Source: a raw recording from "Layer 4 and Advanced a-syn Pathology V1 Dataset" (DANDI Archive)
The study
Alpha-synuclein preformed fibrils, which seed Lewy-like aggregates, were injected into mouse primary visual cortex (V1), and neuronal calcium was imaged there in vivo. One set covers layer 4 (Scnn1a-Cre:GCaMP8s mice, 3-6 months after injection); the other covers advanced pathology (Thy1-jRGECO1a mice, 11-13 months).

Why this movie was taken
It is one of many runs, spontaneous or with visual stimulation (labelled DG, read as drifting gratings), collected to follow V1 activity. This is a spontaneous run in live Thy1-jRGECO1a mouse 1127, 13 months after injection; whether it received fibrils or was a control is not stated. Two-photon imaging of jRGECO1a, a red calcium indicator in excitatory neurons that brightens when they fire; it does not label aggregates. Left: fluorescence, fixed contrast. Right: dF/F over each pixel's 30th percentile in this clip, black 0% to white +57%; fine speckle is noise, embossed edges are tissue motion. Raw rate 10 Hz; 4 raw frames averaged per frame (about 0.4 s), 150 frames, 0-59.6 s, an excerpt (raw frames 13-612 of 3000). Frames were rigidly aligned and smoothed in time and space, so fast events are blurred; bleaching is uncorrected. Scale not recorded; the view may be rotated or mirrored. Not chosen for content; it may be uneventful.

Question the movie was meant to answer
What spontaneous calcium activity, if any, occurs in this field, where and when, and is it confined to single cells or shared across the field?

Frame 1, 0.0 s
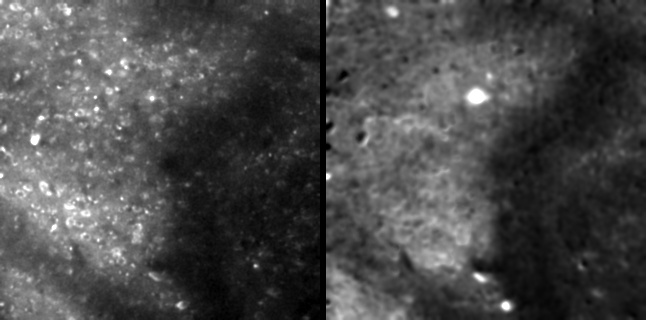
Excitatory neurons of V1 are being watched in a live mouse with no visual stimulus, so their firing reflects ongoing circuit activity and brain state. When a neuron fires, voltage-gated channels admit calcium and jRGECO1a brightens; as calcium is cleared the signal falls by half in about 0.1-0.2 s in Thy1 lines (PMC6181368), faster than one frame here. Many somata here appear as rings, as expected when the indicator fills cytoplasm but spares the nucleus; the haze between them is neuropil, the pooled dendrites and axons. The small, very bright puncta may be processes or indicator stored in lysosomes, where jRGECO1a accumulates in these mice (PMC6181368), so brightness alone does not mean firing. The broad dim band is probably shadowed by an overlying vessel, though uneven expression is possible.

At the start, a few compact sources stand out from a raised background. One beside the dim band glows at about twice its baseline, with smaller ones near the top and along the band's lower edge, consistent with a few cells already in calcium transients. Neuropil is raised some 20-30% throughout, in the dim tissue as well as the well-lit tissue, which could be shared input activity, but early bleaching or a focus shift could mimic it. The paired dark-light edges around a bright cell on the far side reflect tissue displacement. Whether these signals decay will be the test; fibril treatment is unknown.

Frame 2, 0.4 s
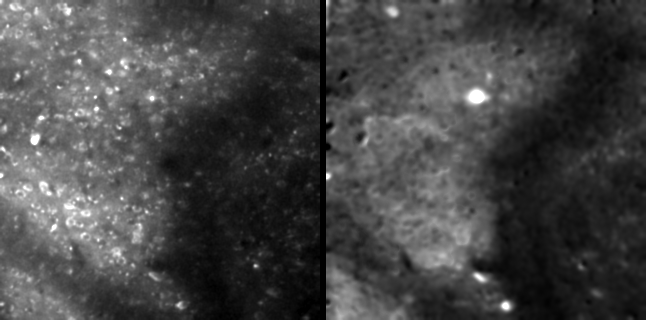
The strongest source, beside the dim band, stays at about twice its baseline and no new soma switches on over this 0.4 s. Temporal smoothing alone would carry some signal across so short a step, so this cannot separate continued firing from a decaying transient. The neuropil is already falling everywhere, by about 2-4 points of its 20-30% elevation, in the upper tissue, the centre and the lower left alike. A fall shared by the whole field suits bleaching, focus settling or waning shared input, not events in single cells.

The elevation seems to stop at the dim bands, but that boundary is mostly made by the display, which damps dim pixels. In the fluorescence, tissue beyond the main dim band is raised about as much as the well-lit side, so the vessel does not mark an edge of activity. One correction: the elongated bright source at the well-lit tissue's lower edge sits against a dark patch, so it may be tissue displacement rather than the transient I suggested.

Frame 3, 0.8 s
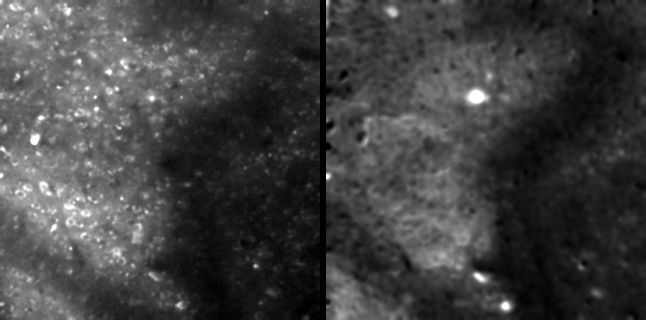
The sparse pattern holds, with no clear new soma recruited. The strongest source, beside the dim band, is still about twice its baseline after 0.8 s. Its signal exceeds the top of the dF/F range; the fluorescence has eased by only about 5 points, although its brightest core is itself saturated. It consists of a compact, filled bright spot inside a broader glow rather than a clear ring, so it could be a small active soma, a process cut in cross-section, or a structure brought into focus. A return to baseline followed by a fresh rise would favour firing.

The neuropil elevation keeps easing over the whole field, by another 2-3 points. Such a gradual, general fall could be a shared input fading, but bleaching or a focus change fits as well. The soma-sized spot across the dim band, near the lower edge, rises from about 38% to 46% above baseline in the fluorescence, and the elongated source rises slightly with it, a first hint of a local increase against the falling background.

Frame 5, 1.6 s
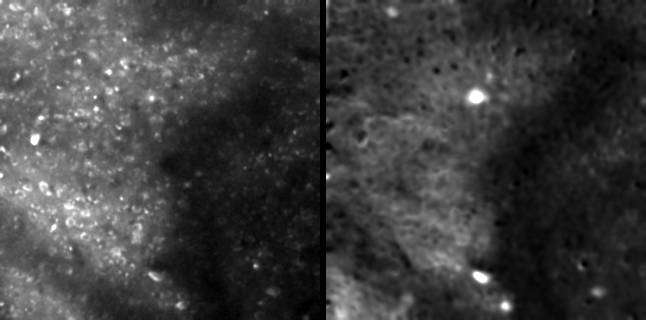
Several lower-field structures brighten together, so a shared local signal is more likely than one neuron firing alone. Between 1.2 and 1.6 s the elongated source at the well-lit tissue's lower edge jumps from about 74% to 109% above baseline and broadens to soma size, in the fluorescence as well as in dF/F. The dark patch beside it does not deepen to match, so displacement alone looks incomplete. The soma across the dim band rises from about 52% to 70% in the same step. The compact neighbour, already high, gains only slightly, and a dimmer spot beside it appears. Neuropil in the lower-left strip and the lower dim tissue lifts by about 4 points as well.

Meanwhile neuropil in the upper and middle tissue is flat or still fading, so the rise is regional rather than field-wide. Shared input to lower-field neurons would produce this, but so would a small depth change there. The strongest source stays above the dF/F range and does not join: its fluorescence barely changes.

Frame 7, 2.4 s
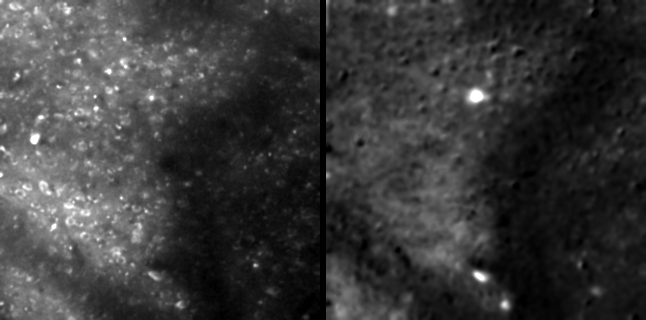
The lower-field signal collapses together. The elongated source peaks near 114% above baseline at 2.0 s and drops to about 73% by 2.4 s; the compact neighbour and the soma across the dim band, also highest at 2.0 s, fall in the same step. A brief burst of firing in a few neurons followed by calcium clearance fits, since the indicator is fast enough to follow it.

The neuropil around them falls too, by 7-9 points in the lower-left strip and the lower dim tissue but only about 1 point in the upper tissue. The event therefore includes background as well as cells in one part of the field. That leaves shared local input or a regional depth change, and makes bleaching an unlikely cause of this step. Paired dark-light edges sharpen across many cells in the upper tissue, so the brain has shifted slightly and position may contribute. The strongest source is still off the top of the dF/F range, with its fluorescence almost steady. No new cell switches on.

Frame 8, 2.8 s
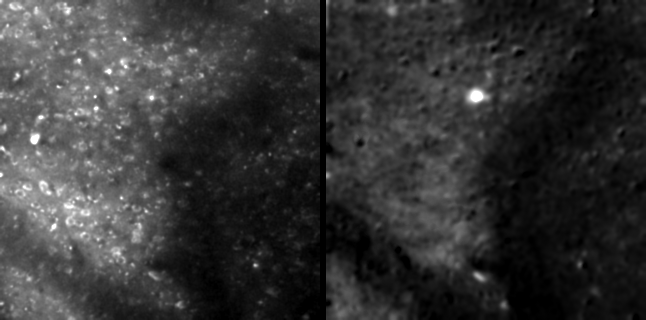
The neuron at the well-lit tissue's lower edge keeps clearing calcium and is probably no longer firing strongly. Its elongated signal, still saturated at its core at 2.4 s, shrinks to a thin, dimmer streak. The compact source just beyond it drops sharply too, and the faint soma across the dim band nearly disappears. The paired edges in the upper tissue soften rather than sharpen over this step, so the tissue shift I raised at 2.4 s is a less likely cause of these falls, although a focus change could still contribute. The remaining streak lies beside the persistent dark patch and may be partly displacement.

Neuropil continues to fade, reaching the clip's baseline in much of the dim strip at the lower left while staying mildly raised in the centre. That unevenness fits a waning input or slow focus drift better than uniform bleaching. The strongest source is still off the top of the dF/F range, which hides a slow loss: its fluorescence has eased from about 113% to 103% above baseline since the start. It takes no part in the sudden lower-field fall.

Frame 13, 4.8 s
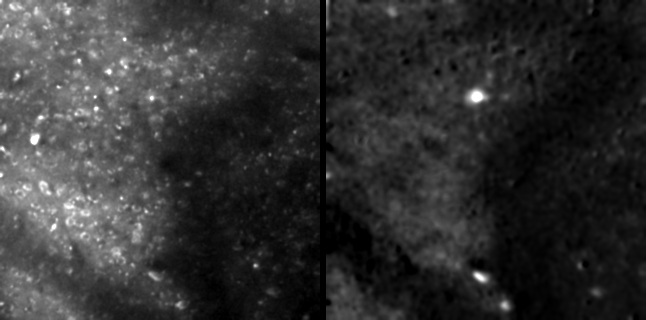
The lower neurons brighten together again. The elongated source at the well-lit tissue's lower edge, still a weak streak at 3.2 s, climbs from about 34% to 90% above baseline by 4.0 s. Its compact neighbour and the soma across the dim band rise in the same steps. The elongated source and its neighbour then drop by 4.4 s and level off, remaining raised at 4.8 s, while the soma across the band hardly falls. A plateau like this is too long for clearance of one burst by so fast an indicator; a few further spikes could hold it up. Repetition and a common onset fit neurons sharing an input.

The neuropil does not stay apart, however. It lifts by about 5-7 points at 3.6-4.0 s in the lower-left strip and the lower dim tissue, with little change in the upper tissue, then falls again. A local input reaching cells and their processes could drive both signals, although a depth change confined to that region could mimic it. The strongest source stays above the dF/F range and only eases in the fluorescence, so it does not join in.

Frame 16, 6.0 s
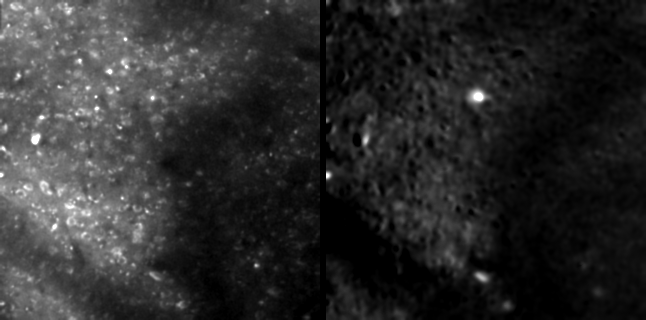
The lower cells surge a third time, then dim as the brain shifts sideways. At 5.2 s the elongated source returns to about 91% above baseline, as high as at 4.0 s, and its compact neighbour and the soma across the dim band rise with it, the soma higher than before. All three then fall, to roughly half or less by 6.0 s, but none reaches baseline. Lower-field neuropil rises and falls over the same steps, so renewed firing to a local input and a regional depth change both remain possible.

The tissue moves between 5.2 and 6.0 s. A dark-light pair sharpens around the brightest cell on the far side, and embossed edges spread through the well-lit tissue, strongest at 6.0 s. The mouse may have moved, so focus change could explain part of the late dimming. The lower-left dim band sinks below baseline, perhaps because a vessel shadow shifted or widened. A source at the tissue's far edge brightens, more likely from displacement than firing. The strongest source loses signal fastest in this same interval, from about 91% to 67% above baseline in the fluorescence, although dF/F hides most of it. That timing suggests position contributes to its brightness.

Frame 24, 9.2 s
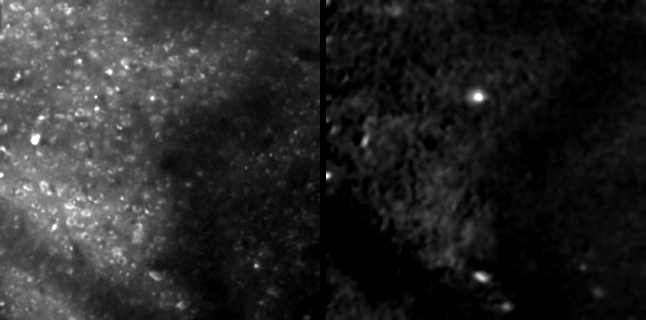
The three sources along the lower field, the elongated one, its compact neighbour and the faint soma across the dim band, rise and fall together twice more. They peak at 6.8 s, drop by 7.6 s when the neighbour almost vanishes, surge again at 8.4-8.8 s and dim by 9.2 s. Shared input could make these neurons fire in repeated bursts about 2 s apart. The fast falls do not argue against this, because jRGECO1a in such mice loses half its signal within 0.1-0.2 s once calcium is cleared (PMC6181368).

However, neuropil in the lower-left strip and in the dim tissue on the other side of the vessel shadow brightens and darkens in the same rhythm, and a faint round spot in the adjacent band shows only around the first peak. The sideways position of the brain is nearly steady through both cycles, so lateral shift is not the cause. Rocking of the focus in this part of the brain remains a serious alternative to a local network rhythm.

Neuropil in the upper tissue barely swings, while displacement edges soften by 9.2 s. The strongest source declines slowly to a little over half its starting elevation without following the cycles, so nothing indicates a field-wide burst.

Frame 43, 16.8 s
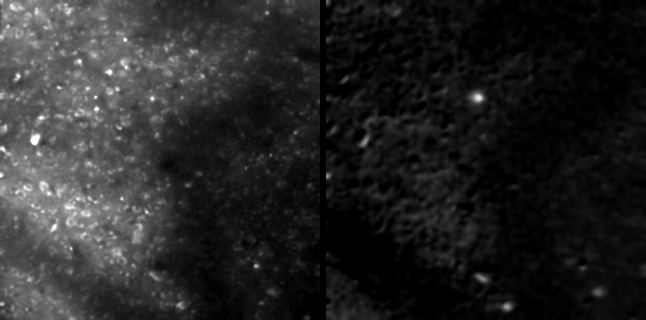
The lower neurons keep cycling together, and sideways movement does not set the rhythm. The elongated source, its neighbour and the soma across the dim band brighten at 11.2-12.0, 13.6-14.0 and 15.2 s, with lows at 12.8, 14.4 and 16.0 s. Lower-field neuropil follows most of these swings. The tissue does slip back toward its earlier position at 12.0-12.8 s, when the embossed edges and the dark-light pair around the far-side cell disappear, but the later cycles continue after it has settled again. Shared local input or a regional depth change remain. Some separation appears at 16.8 s, when the soma is stronger while the elongated source has dimmed, which a purely common shift would not easily give.

Neuropil brightens briefly around 10.4 s across the well-lit tissue, the dim band and the lower-left strip, and the three sources rise modestly too. This is the widest shared signal of the interval, but a slight focus or light change fits as well as input.

The strongest source keeps falling, from about 56% to 42% above baseline. It brightens for a moment near 12.4 s as the tissue slips back, so part of its signal depends on position. So slow a decline suits waning sustained activity or focus drift, not a single spike burst.

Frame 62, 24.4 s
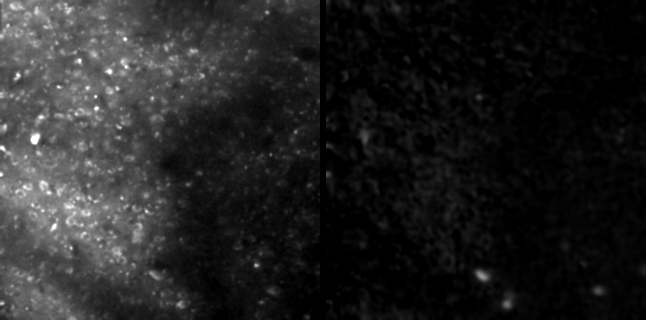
The strongest source, beside the dim band, finally loses its signal. It falls steadily from about 42% above baseline at 16.8 s to 14% at 22.0 s and 7% at 24.4 s. It does not rebound at any of the lower-field surges, so its course is local. The fall takes seconds where the indicator itself needs only a fraction of one, so a single burst is excluded; a neuron or process winding down from sustained high calcium is plausible, but slow loss of focus on a small structure remains possible.

The three lower sources shrink and vanish by 19.2 s, then surge at 20.8, 22.4 and 24.0 s, with lows at 21.6 and 23.2 s between. The largest surge, at 22.4 s, takes all three to about 55-75% above baseline. Lower-field neuropil brightens and darkens with every cycle, on both sides of the vessel shadow. A local population bursting every 1.6 s or so could do this, as could focus rocking in that region. Sideways position hardly changes as the sources disappear at 19.2 s, so lateral displacement is not the reason.

Upper neuropil fades further, with no field-wide burst.

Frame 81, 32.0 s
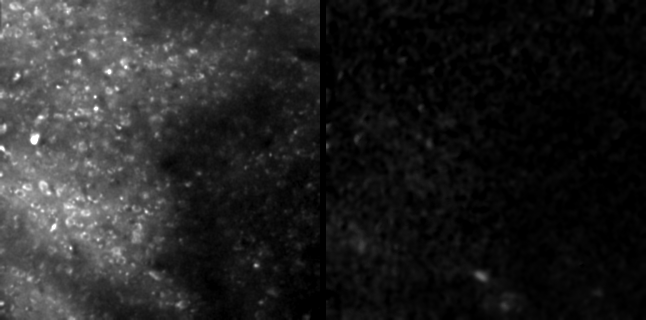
The three lower sources keep fluctuating, but they now partly separate, so cell-specific firing probably contributes alongside the shared regional change. The faint soma fades by 25.2 s while the elongated source and its neighbour stay bright. By 28.0 s the soma is visible again while the neighbour is nearly gone and the elongated source is weak. A uniform focus shift would not easily produce that order, although tilt of the tissue could.

The next swing is shared: the elongated source, neighbour and soma surge by 29.6 s as lower-left neuropil rises, then all three vanish at 30.8 s as the lower field darkens. This again favours a regional cause, either common input or focus. At 32.0 s all three are rising once more, the elongated source furthest ahead.

A weak, diffuse patch near the lower-left dim band has emerged by about 28.0 s and persists through that drop. That band had been dimmer than baseline earlier, so this is probably slow tissue or vessel drift, though out-of-focus activity is possible. The formerly strongest source does not recover, and no field-wide burst appears. The crescent on the bright far-side cell still looks like displacement.

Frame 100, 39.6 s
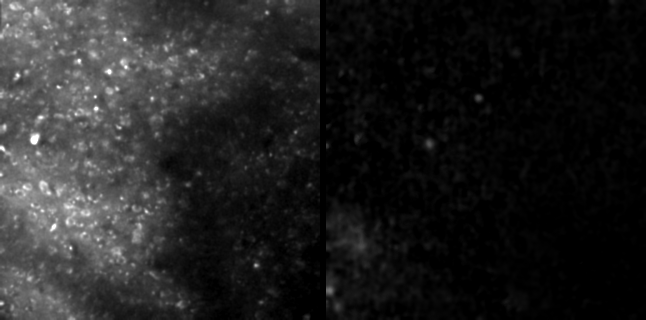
The lower neurons surge together twice more and then fall quiet, while two small spots in the upper tissue rise. The elongated source, its neighbour and the soma across the dim band peak at 32.4 s, at about 55%, 42% and 38% above baseline, and are gone by 33.6 s. They return more weakly at 34.8 s and fade by 36.0 s. Lower-field neuropil lifts at both peaks. Through 39.6 s only the neighbour stirs, faintly near 39.2 s, a longer silence than their earlier dips.

A compact spot beside the dim band reaches about 16% by 35.6 s. It lies where the formerly strongest source had been, so it is probably the same structure returning weakly. It appears as displaced tissue moves back, so position may have revealed it. The second, lower spot behaves differently: it is already near 12% by 32.4 s, when the tissue is only starting to shift, and climbs to about 15% by 39.2 s. Modest sustained firing is plausible there, and the different onsets argue against one plane change lifting both. At 37.2 s the far-side cell is raised around its whole rim, so focus does vary.

The diffuse patch near the lower-left dim band pulses at 34.8 s with the lower field but otherwise changes slowly, favouring drift or out-of-focus signal. Activity stays local.

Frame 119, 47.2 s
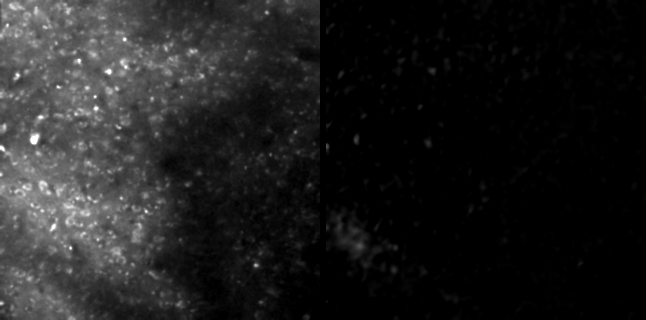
The lower neurons become active again as a group, with unequal strength in different cells. A small rise at 41.2-41.6 s is led by the soma across the dim band. At 43.2 s the compact neighbour and that soma rise by some 20-30% while the elongated source barely stirs. All are low at 44.8 s. At 46.0-46.4 s all three brighten, the elongated source now about equal to its neighbour, and by 47.2 s they are gone. The changing balance suggests cell-specific firing contributes. Lower-field neuropil lifts at each of these times and falls between them, so shared input or focus changes may still pace the region.

The upper of the two spots in the upper tissue, where the formerly strongest source had been, holds near 10% until 43.6 s and is almost gone by 44.8 s. The lower one dims from about 14% to 6%. Declines over seconds suit waning sustained activity or drift. Because the lower sources returned while both were still raised, the two groups do not simply trade places with one change of plane. The diffuse patch persists without transient-like decay, contracting slightly when the surrounding neuropil darkens. No field-wide burst occurs.

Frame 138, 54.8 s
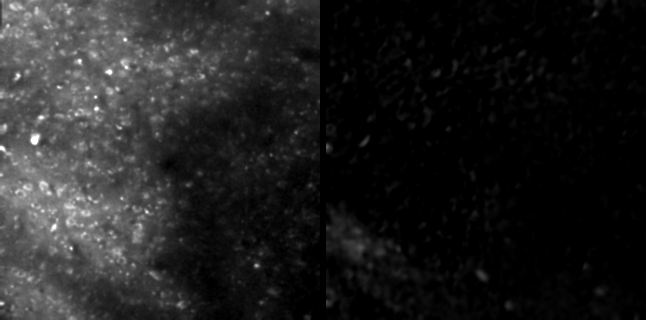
The lower neurons produce only weak, brief signals, and the field is otherwise quiet. The elongated source, its neighbour and the soma across the dim band rise together at 48.0 s, by roughly 10-25%, are gone by 48.8 s, and stay near or below baseline through 53.6 s apart from a faint lift of the neighbour and soma at 50.8 s. All three return at 54.4 s, at 14-18%, and are already falling at 54.8 s, well below their earlier peaks. Shared input could drive these bursts. However, lower-field neuropil lifts both times, and the second return coincides with embossed edges across the upper tissue and a crescent on the bright far-side cell, so movement or a focus change probably contributes.

A compact mid-tissue spot, the lower of the two I described, weakens to about 3% at 51.6 s, recovers to 7% by 53.6 s and fades by 54.8 s, roughly in step with the far-side cell's changing rim. That weakens my suggestion of sustained firing there.

The diffuse patch contracts at 51.2 s, then spreads along the dim band by 54.8 s, still without a burst-like decay. This favours slow optical or tissue drift, though out-of-focus activity remains possible. The formerly strongest source stays low.

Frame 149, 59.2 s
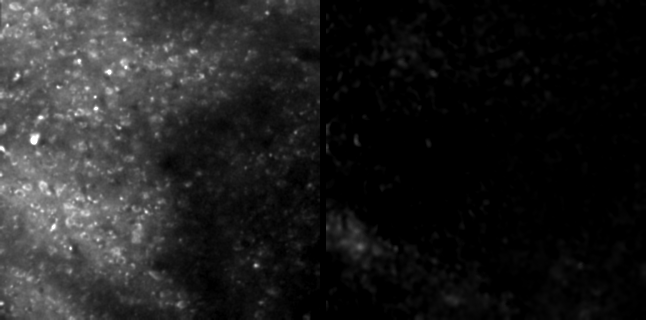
The three lower sources make one more small lift and then fall quiet. The neighbour and the faint soma show a few per cent of signal at 55.6-56.0 s, the elongated source almost none, and all three are below baseline by 56.4 s. A still weaker lift comes near 58.0 s. Lower-field neuropil dims and lifts with them. At 59.2 s that neuropil is rising again, and the three sources are climbing from their lows too, still only 3-9% above baseline. Cells and surrounding neuropil therefore remain coupled, as a local input or a regional focus change would make them, and this interval gives no sign of one cell firing alone.

A compact mid-tissue spot, probably the one that faded at 54.8 s, returns weakly by 55.6 s, stays near 6% around 56.8 s and weakens by 59.2 s. The far-side cell's crescent persists alongside it, so displacement remains likely. Upper neuropil rises slightly from 56.4 s, by only 1-2%, too weakly to call a shared burst.

The diffuse patch contracts at 58.4 s and spreads again, still without transient-like decay, favouring slow drift.

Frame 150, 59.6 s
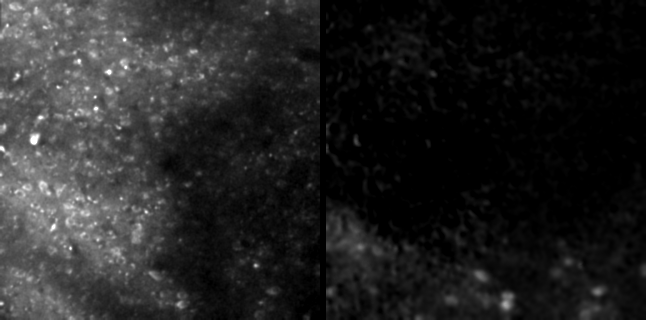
The lower field brightens as a whole in the final 0.4 s, the strongest shared rise there since the opening seconds. The elongated source goes from about 3% to 26% above baseline, its compact neighbour from 4% to 38% and the soma across the dim band from 9% to 57%, in the fluorescence as well as in dF/F. Weaker soma-sized spots nearby and one at the far edge join them. Several neurons firing together to a local input is plausible, and the lift at 59.2 s was its beginning.

Neuropil rises too, by around 6-20% along the lower field on both sides of the vessel shadow. The rise grades smoothly away toward the centre and is under 1% in the upper tissue, so the event is regional rather than field-wide. A depth change that grows toward that side of the view remains a serious alternative, because a vessel shadow should not be crossed so evenly by chance; the far-side cell's crescent barely changes, which argues only against a new sideways shift. Being the last frame, it is less smoothed in time than the others, which exaggerates the jump. The clip ends before any decay could test for calcium clearance.

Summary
Excitatory neurons in V1 keep firing without a stimulus. Spikes admit calcium, jRGECO1a brightens, and the signal halves in 0.1-0.2 s as calcium is cleared (PMC6181368). Here most labelled somata showed no clear transient. Neuropil began 20-30% above baseline across the whole field, including the dim tissue, and fell with a time constant of about 4-5 s. The excerpt starts about 1 s into the recording, and excerpts from later in other runs begin only 1-10% high, so start-of-run bleaching or focus settling is at least as likely as waning input. One compact source beside the dim band began at about twice its baseline and declined from the start: about 67% at 6 s, 42% at 17 s, 14% at 22 s. Its losses and gains partly followed sideways shifts of the tissue. The upper spot at about 35-45 s lies where that source had been, so it was probably the same structure returning weakly.

Three sources in the lower field brightened together again and again, at intervals mostly of 1.2-2.8 s, with peaks near 2.0, 4.0, 5.2, 6.8, 8.6, 14.0, 15.2, 20.8, 22.4, 24.0, 29.6, 32.4 and 34.8 s. They were nearly silent from about 36 to 41 s, weak at 41-55 s, and rose again with several neighbours at 59.6 s. Neuropil throughout the lower field followed the same rhythm.

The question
The movie answers this partly. Candidate activity was local: one slowly declining source (0.0, 2.4 and 9.2 s, with a weak spot there at 39.6 s) and an intermittent lower group (2.0, 9.2 and 59.6 s). The first ignored the lower group's swings, so it is confined to one structure. The lower group is shared regionally, not cell by cell: the sources correlate strongly with each other and with distant lower-field neuropil, on both sides of a vessel shadow. The swing is synchronous across the width of the view and grows steadily toward its lower edge. A spontaneous run from another mouse shows a weaker band of fluctuation along the same edge, which raises suspicion of an imaging or depth effect; two other runs from this mouse show little of it. Some differences between cells remain (25-28, 43 s). I saw no convincing field-wide burst; the raised neuropil at 0.0 s was already present, so its cause is unknown. Firing cannot be firmly separated from focus change, and nothing here shows an effect of fibrils.

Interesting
1. The compact source fell over more than 20 s, about a hundred times slower than the indicator, and returned weakly. Sustained firing or poor calcium clearance in one neuron or process is possible; slow focus loss is also possible, and its dependence on tissue position favours some of that. Confidence in a biological cause: low to moderate. Test with fast volumetric imaging alongside a calcium-insensitive fluorophore, and look for the same behaviour in other runs.

2. The lower sources pulsed every 2 s or so with the neuropil around them. They could be a local ensemble sharing a slow input, or tissue moving in depth; axial shifts of several microns occur in awake mice and alter small structures (PMC7318612). The sources changed about ten times more than nearby neuropil, so a simple change of light is not enough. Confidence in an ensemble: low. Test by rotating the scan field to see whether the band follows the tissue or the scan, with axial motion tracking, breathing, locomotion and pupil recording.

3. Many bright puncta kept their brightness while dF/F stayed near baseline (39.6 s), and bright structures faded less than neuropil in the opening seconds. They may be indicator accumulated in lysosomes, which is known in these mouse lines (PMC6181368) and which ageing or pathology could increase, or simply inactive processes. Confidence that most are not firing: moderate; that they are lysosomal: moderate. Test with LAMP1 and phospho-synuclein staining of the same field, comparing fibril-injected and control mice.

